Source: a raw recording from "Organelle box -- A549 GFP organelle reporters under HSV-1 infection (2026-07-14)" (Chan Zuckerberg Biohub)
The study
Live A549 human lung adenocarcinoma cells, each well carrying one GFP-tagged organelle marker, are left uninfected or infected with mCherry-tagged herpes simplex virus 1 (HSV-1) and imaged on a spinning-disk confocal every 3 hours.

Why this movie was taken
It is one of 32 infected fields (wells C6 and D6) for the marker ATP1B3; 17 uninfected fields (wells A6 and B6) serve as controls. It was not chosen for what it shows. Virus was added at MOI 3. Four panels show one field: top left, GFP-ATP1B3 (plasma membrane marker), a maximum projection that may not span the cells' whole depth; top right, label-free phase reconstructed from brightfield, one plane; bottom left, the virus's mCherry, which fills infected cells, one plane; bottom right, Hoechst (DNA), one plane. There are six frames, at 0, 3, 6, 9, 12 and 15 h after virus was added; 0.351 µm per pixel. Cells can move, divide or detach unseen between frames. Fluorescence is shown at fixed contrast with gamma 0.7, so the brightest parts can saturate. No correction for bleaching, drift or focus was added.

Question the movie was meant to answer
Do the plasma membrane marker, cell shape, nuclear DNA and viral mCherry signal change over 15 h after HSV-1 is added, and if so, when and in which cells?

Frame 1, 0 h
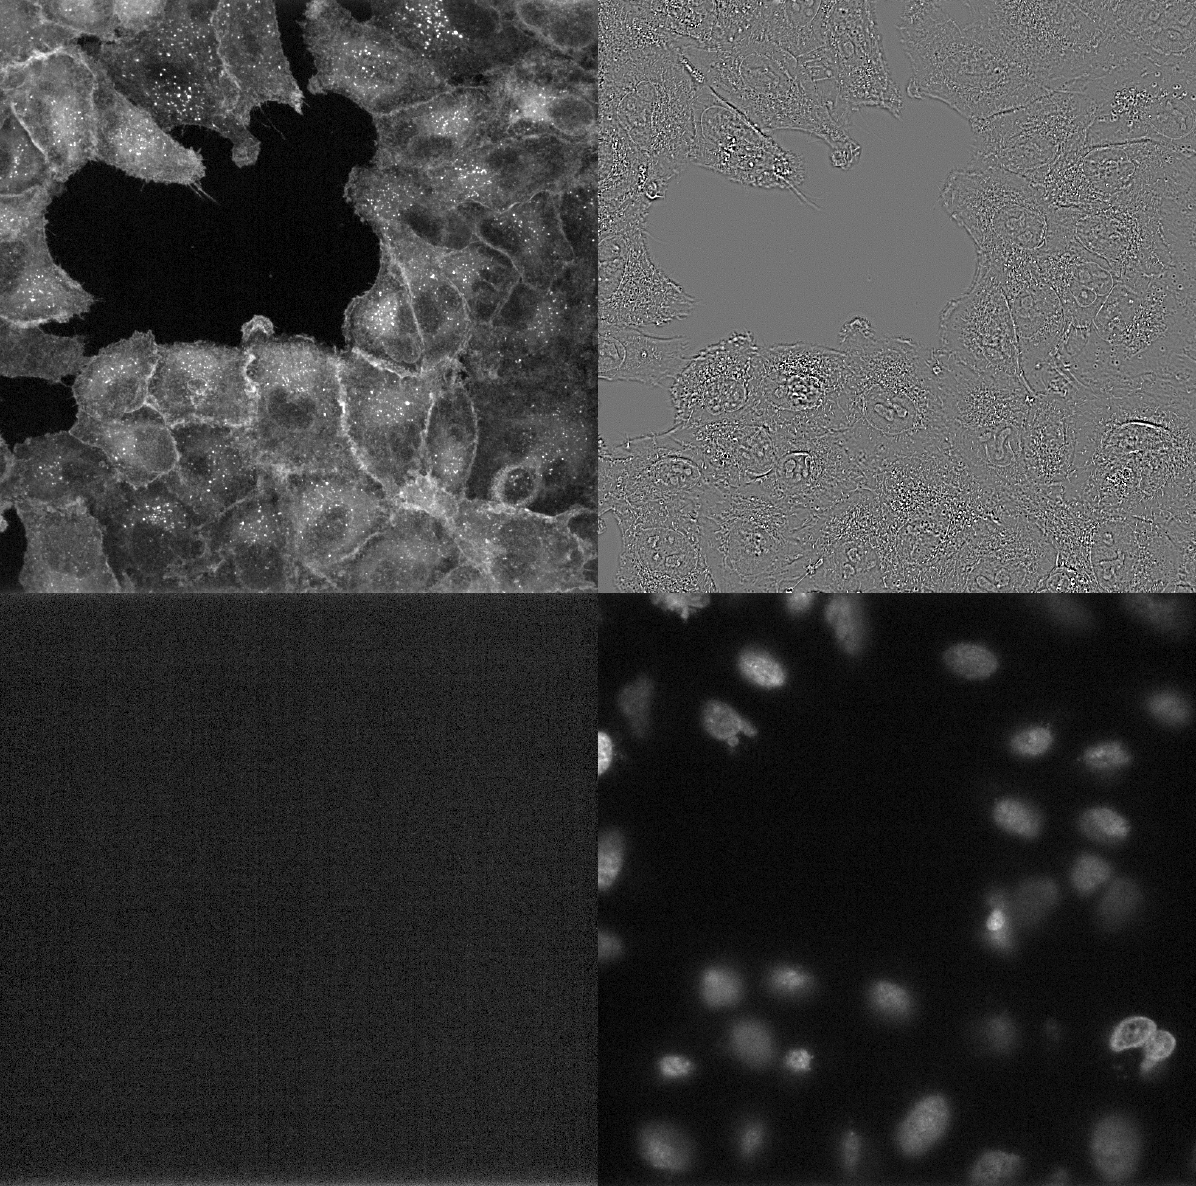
These A549 cells form a lung epithelial sheet whose plasma membranes are reported by GFP-ATP1B3, the β3 subunit of the Na⁺/K⁺-ATPase. The β subunit normally joins the catalytic α subunit in the ER and escorts it to the surface, where the pump exports Na⁺ and imports K⁺. The marker follows that route here: it lines cell borders, most strongly where neighbouring membranes abut, and covers the cell surfaces, while bright puncta clustered near many nuclei are probably endosomes, lysosomes or Golgi-derived carriers.

The cells are spread and adherent around a cell-free gap, and those at its edge extend ruffles and fine membrane processes, consistent with an active actin cortex. Most nuclei are oval with fairly even Hoechst, but a few are lobed or compact, and one adjacent pair has rim-bright DNA. At 0 h these oddities are pre-existing variation or damage, not viral effects.

No cell shows mCherry above background, as expected before the virus has expressed its genes. In other work, HSV-1 capsids deliver DNA to the nucleus, immediate-early, early and late genes follow in sequence, and over hours replication compartments displace chromatin and cells round up. At MOI 3 most cells should receive virus, so the experiment asks when each cell turns mCherry-positive and whether its membrane, shape and nucleus change with it.

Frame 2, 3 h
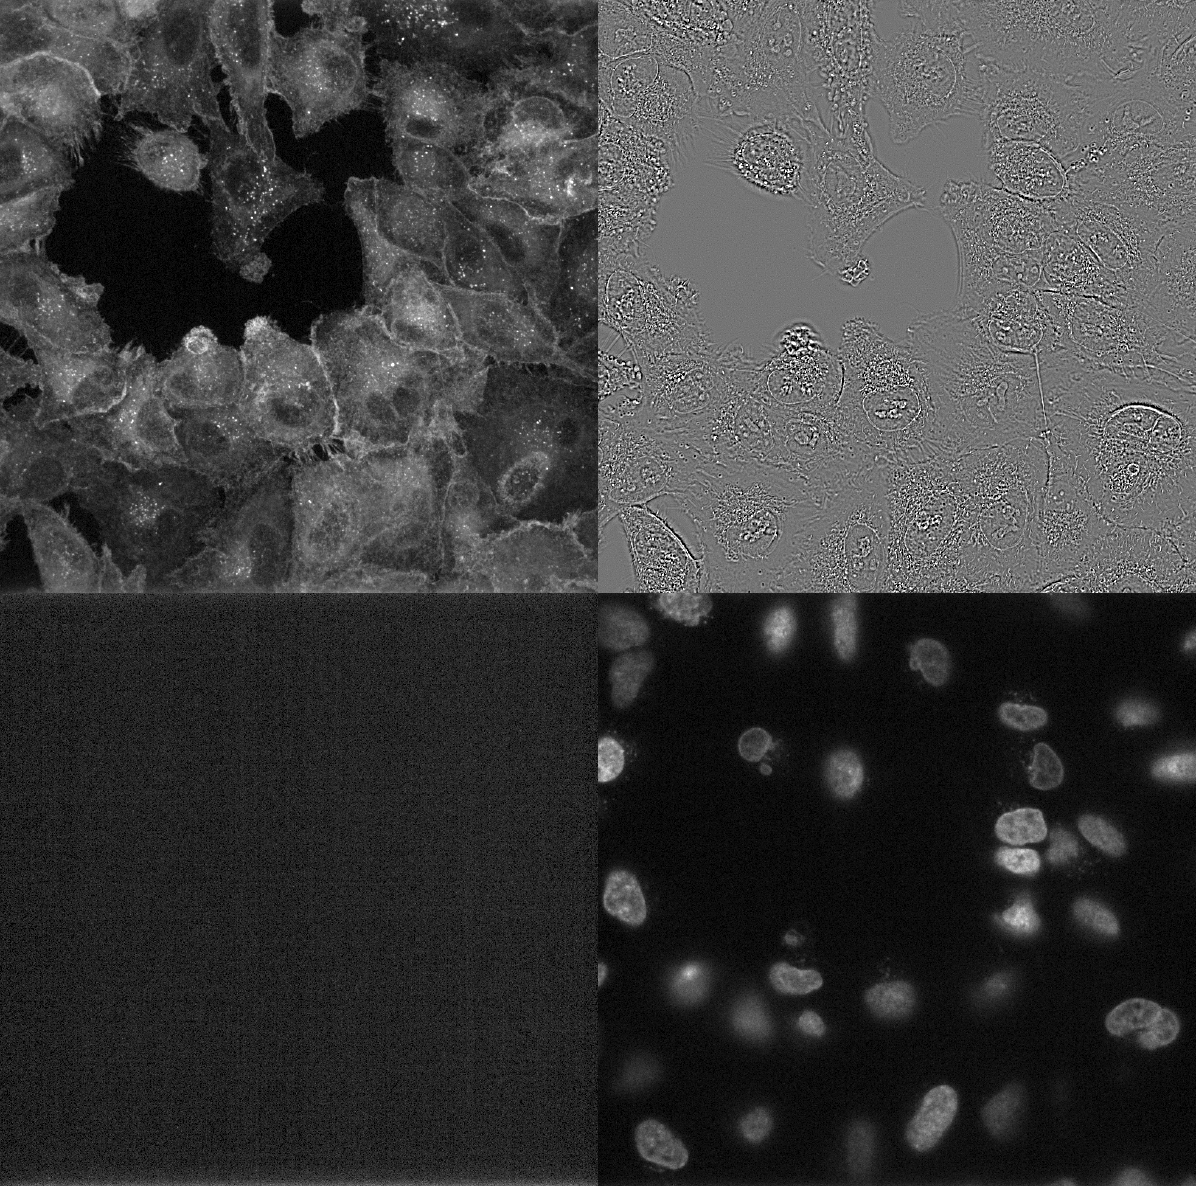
The sheet is remodelling its edges and contacts before any cell makes detectable mCherry. Around the gap, a cell has advanced from the upper edge on a narrow, ruffled tip. A neighbour that was elongated, probably the one with the lobed nucleus, has pulled in and now stands almost alone, rounded and fringed with fine ATP1B3-lined processes. Similar fringes span new slits between cells that were in contact, which suggests retraction fibres left as actomyosin pulls the bodies back while adhesions hold. Uninfected fields also have moving edges and small slits at 3 h, but sampled ones have ruffled margins without such fringes, whereas two other infected fields have them. An early viral effect on adhesion is therefore plausible: in fibroblasts, the virion's own host-shutoff nuclease already degrades cellular mRNAs by 2 h (PMC7925104).

ATP1B3 still marks surfaces, surviving borders and perinuclear puncta, but is about a fifth dimmer than at 0 h, a small change not shared by every infected field. One gap-edge cell carries an ATP1B3-ringed, vesicle-filled protrusion, perhaps a bleb or large vacuole. Several nuclei show sharper rims and texture, but focus has changed, so this is not evidence of chromatin displacement. Dark mCherry means reporter below detection, not absence of viral entry or early transcription.

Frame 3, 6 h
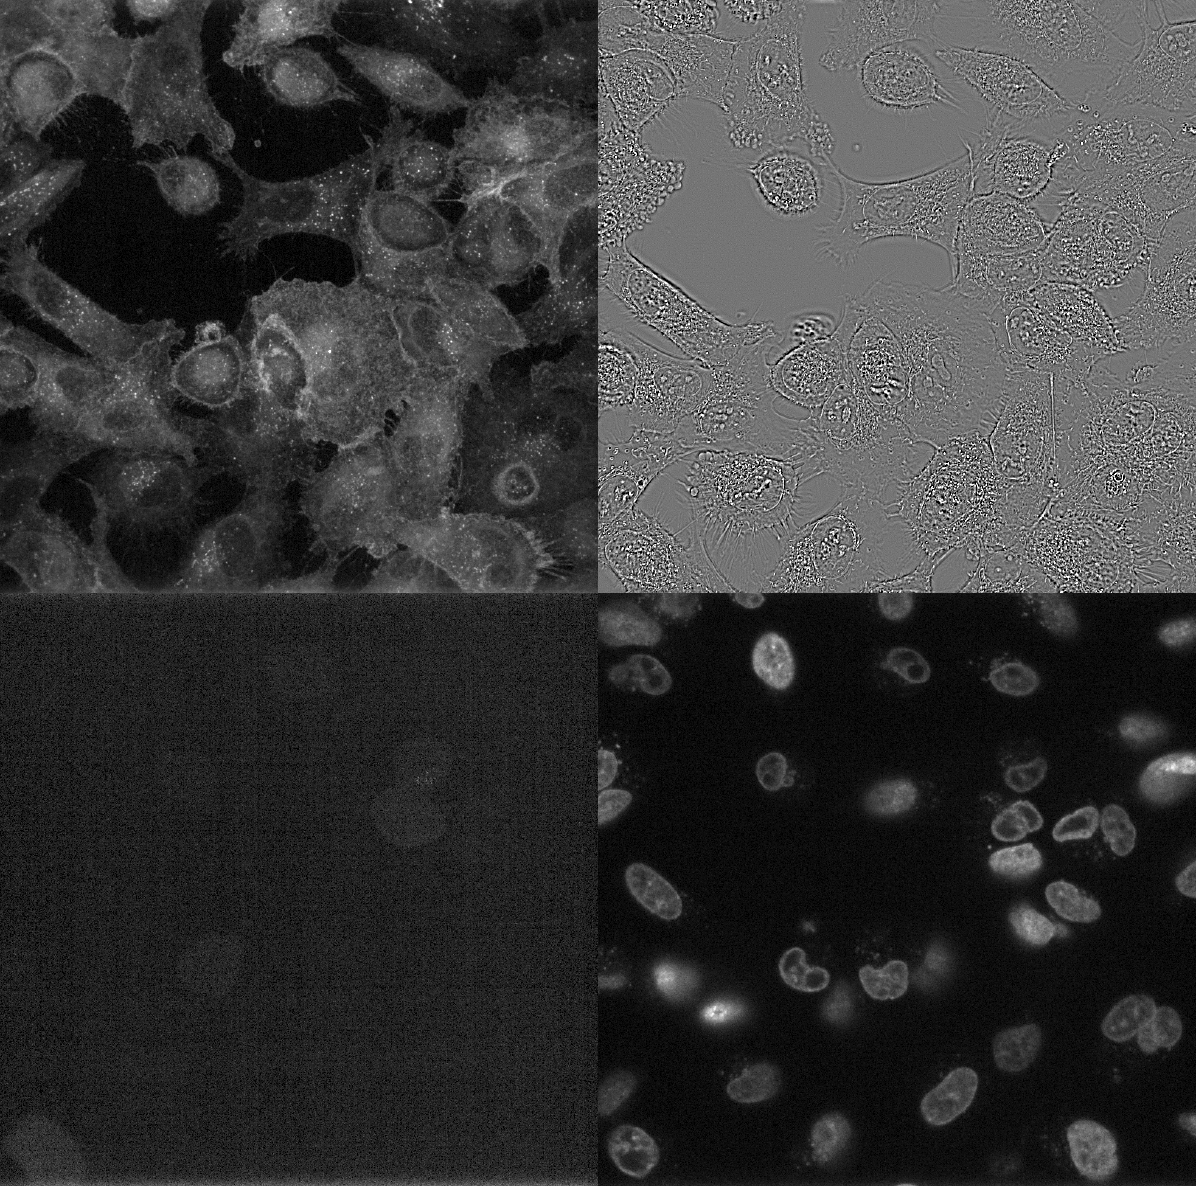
Viral gene expression has now crossed the detection threshold in a minority of cells: faint, diffuse mCherry fills about six cell bodies. In other work, onset within one HSV-1 infection varies by more than 3 h between cells (PMC5671993), so unequal viral dose and cell state probably explain the stagger, and dark cells may still be infected. One cell above and right of the gap already adds fine mCherry puncta to its diffuse signal.

Several positive cells are drawing inward. The gap-edge cell with the vesicle-filled protrusion and one to the right of the gap have become compact, with ATP1B3 outlining the raised body. The lone round cell that had contracted by 3 h is now very faintly positive, so its rounding came before detectable reporter. This fits early cytopathic loss of adhesion and tension. Dark cells remain motile: one has swung across the gap to its right-hand neighbours, while another spreads broadly below.

Nuclei in some positive cells are folded, with rim-bright, hollow-looking DNA, a pattern rare in uninfected fields at this age. Replication compartments are probably pushing chromatin outward, although focus and earlier irregular nuclei contribute. ATP1B3 keeps its place at surfaces and in puncta but has dimmed by over 40% since 0 h, in reporter-dark cells too. Uninfected cells stay nearly as bright, so the loss goes with infection and precedes strong reporter.

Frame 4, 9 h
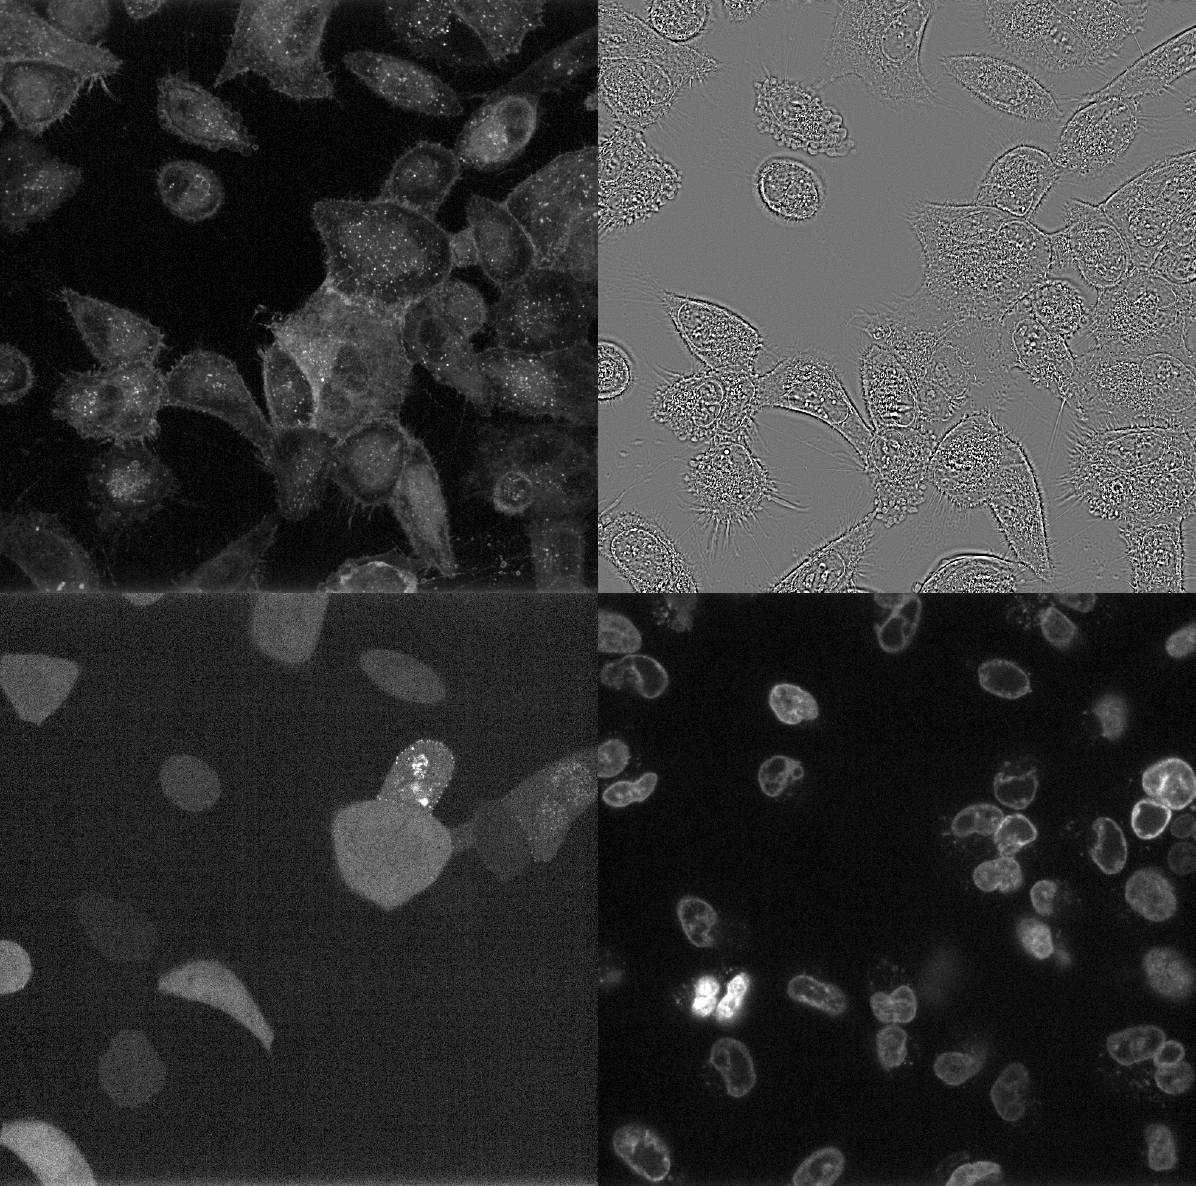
Viral expression has spread and intensified: mCherry now fills about fourteen cells, while neighbours remain dark, so onset is still staggered. The lone round cell is now clearly positive.

The sheet is breaking into spiky, compact or spindle-shaped cells with wider gaps, although some dark cells have retracted too. Uninfected sheets do the opposite and fill their gaps, so the separation goes with infection. To the right of the gap, one evenly mCherry-filled body appears to hold three nuclei without internal ATP1B3 borders, where separate cells lay at 6 h and only a compact one was clearly positive. This suggests glycoprotein-driven fusion, but overlapping cells remain possible. Its upper neighbour carries coarser mCherry puncta at its rim and in clusters over or beside a hollow nucleus, and a cell at the right edge now has many fine ones; these could mark virion assembly or aggregated reporter.

The newly positive spindle cell above the gap has a more hollow, rim-bright nucleus than at 6 h, strengthening the case for chromatin displacement by replication compartments. One dark cell outline holds two very bright nuclei, where two bright nuclei already lay close together at 6 h, so a division since then is not needed to explain them. ATP1B3 still outlines surfaces but has lost about 60% of its starting brightness. Its puncta fade less than the surface after 6 h and so begin to stand out.

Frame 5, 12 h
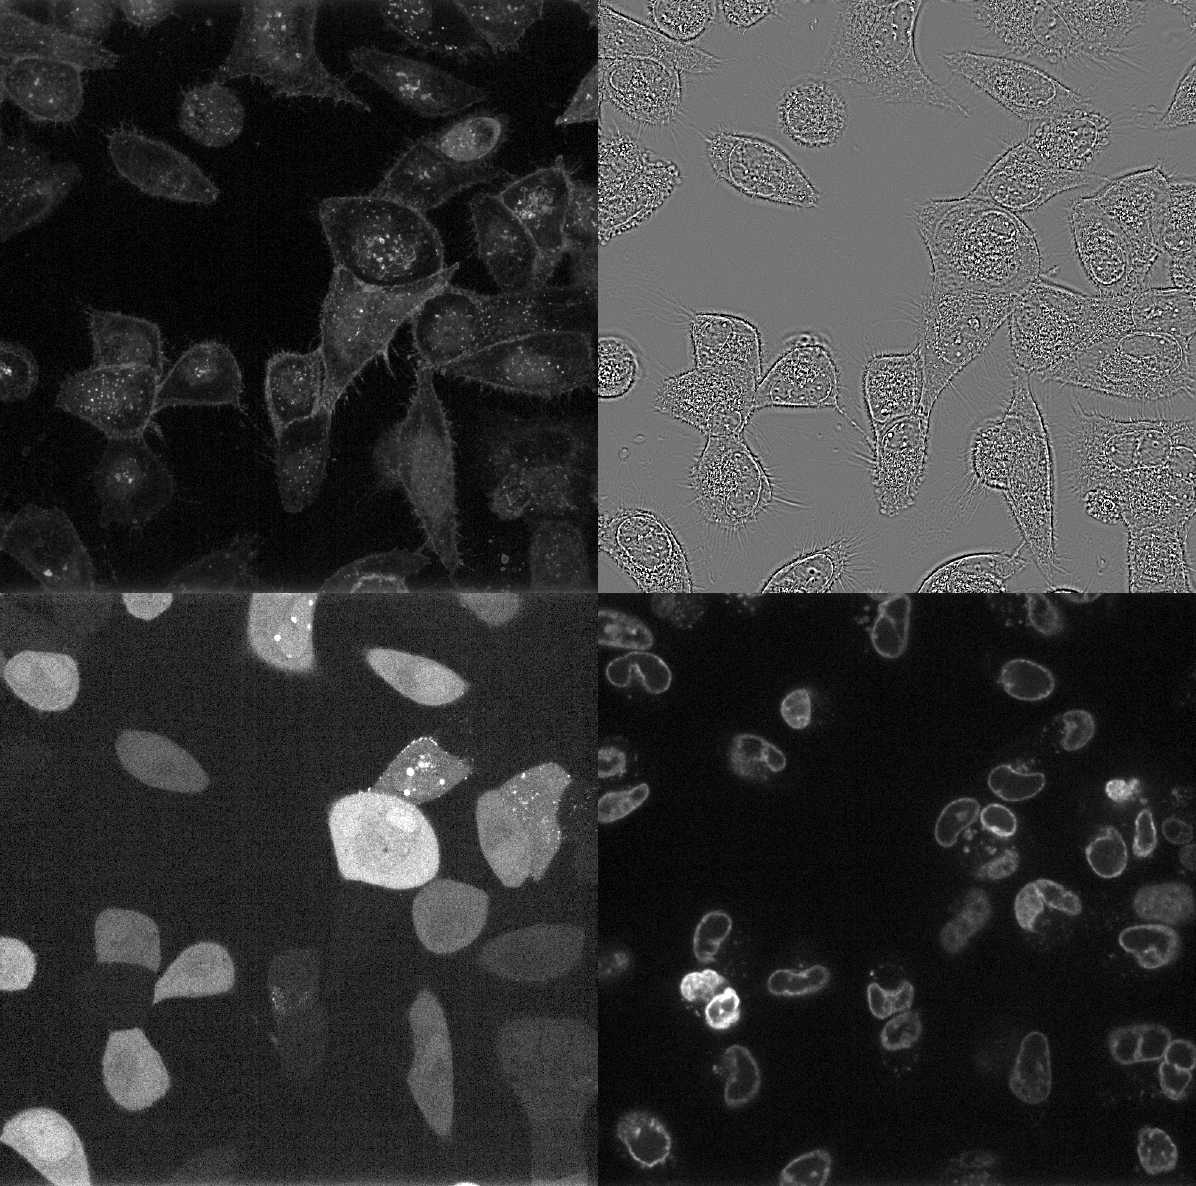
Infection has entered a widespread, strong expression phase. About twenty-five cells now contain mCherry, most 9 h positives are brighter, and previously dark cells around the gap have joined, showing continued staggered onset or some secondary spread. The cell below the trinucleate body is barely above background.

The large body right of the gap has intensified most. One ATP1B3 outline still encloses three nuclei around a central cluster of marker puncta, as expected of a small syncytium, strengthening the fusion reading. mCherry is enriched over one small, hollow nucleus, and bright foci now appear in the top-edge cell, probably viral or reporter aggregates. Below the gap, two newly positive abutting cells still have an ATP1B3 border and a step in mCherry between them.

Rim-bright, folded nuclei are now common, while uninfected nuclei of the same age rarely look so, consistent with replication compartments marginalising chromatin. ATP1B3 still outlines surfaces and contacts at about a quarter of its starting brightness. Puncta beside nuclei stand out mainly because the surface pool has faded faster, perhaps with altered endosomal or Golgi traffic.

Shape does not simply follow expression: the round positive cell has apparently elongated while its blebbing dark neighbour rounded up. The cell with two very bright nuclei stays attached, and one nucleus now shows a bright rim and dark hollows, making ordinary mitosis unlikely.

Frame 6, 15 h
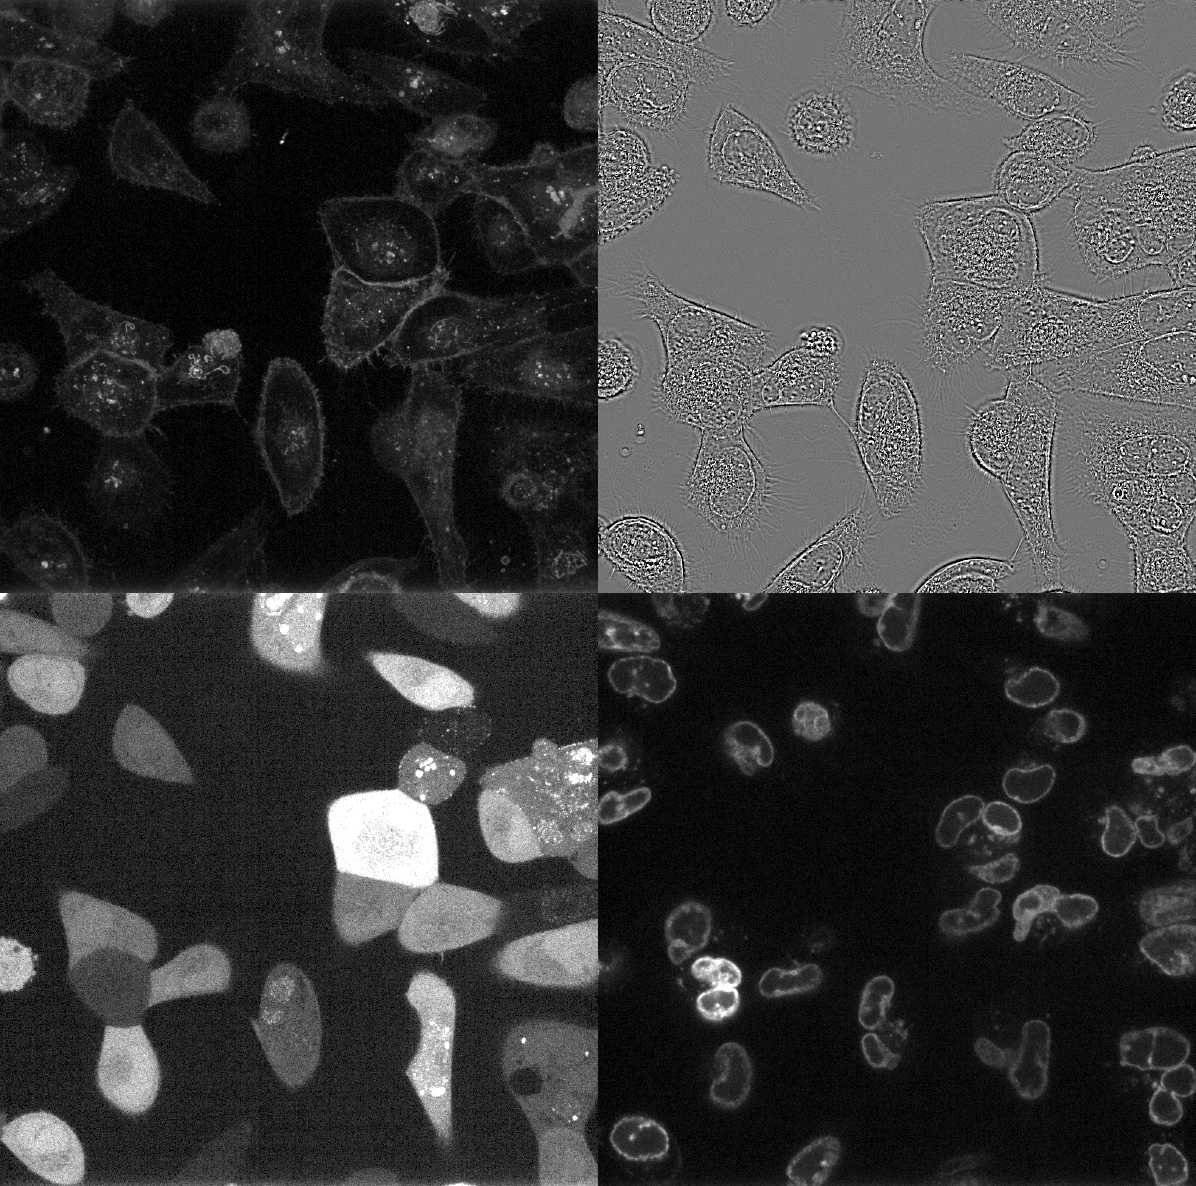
Viral gene expression now reaches nearly every cell, through late-starting cells joining or secondary spread. The contracting cell below the trinucleate body has risen from barely detectable to strong mCherry, and even the neighbour with two very bright nuclei is faintly positive. The round cell above the gap stays dark, so rounding still does not report expression, yet its ATP1B3 has faded like its neighbours', so it may be infected below detection. The trinucleate body is now largely saturated, which hides its internal reporter pattern.

Below the gap, two abutting cells have lost both their ATP1B3 border and their mCherry step. One outline now encloses two nuclei in continuous mCherry, the clearest sign yet of viral glycoprotein-driven fusion, though overlap is possible. Fusion is selective: ATP1B3 borders and sharp mCherry steps still separate other touching cells.

mCherry puncta multiply in several cells, notably a broad cell at the right, suggesting virion assembly or reporter aggregates. Rim-bright nuclei persist. Membranes are remodelling too: the gap-edge cell that bore a vesicle-filled protrusion at 3–6 h again has a large, ATP1B3-rich one, with convoluted marker-rich membranes beside it. The ATP1B3-ringed body seen in one cell since 0 h now appears as a hole in its mCherry, so the virus is unlikely to have made it; it may be a vacuole or engulfed cell. Overall ATP1B3 is down to about a fifth of its starting brightness. Most cells remain attached.

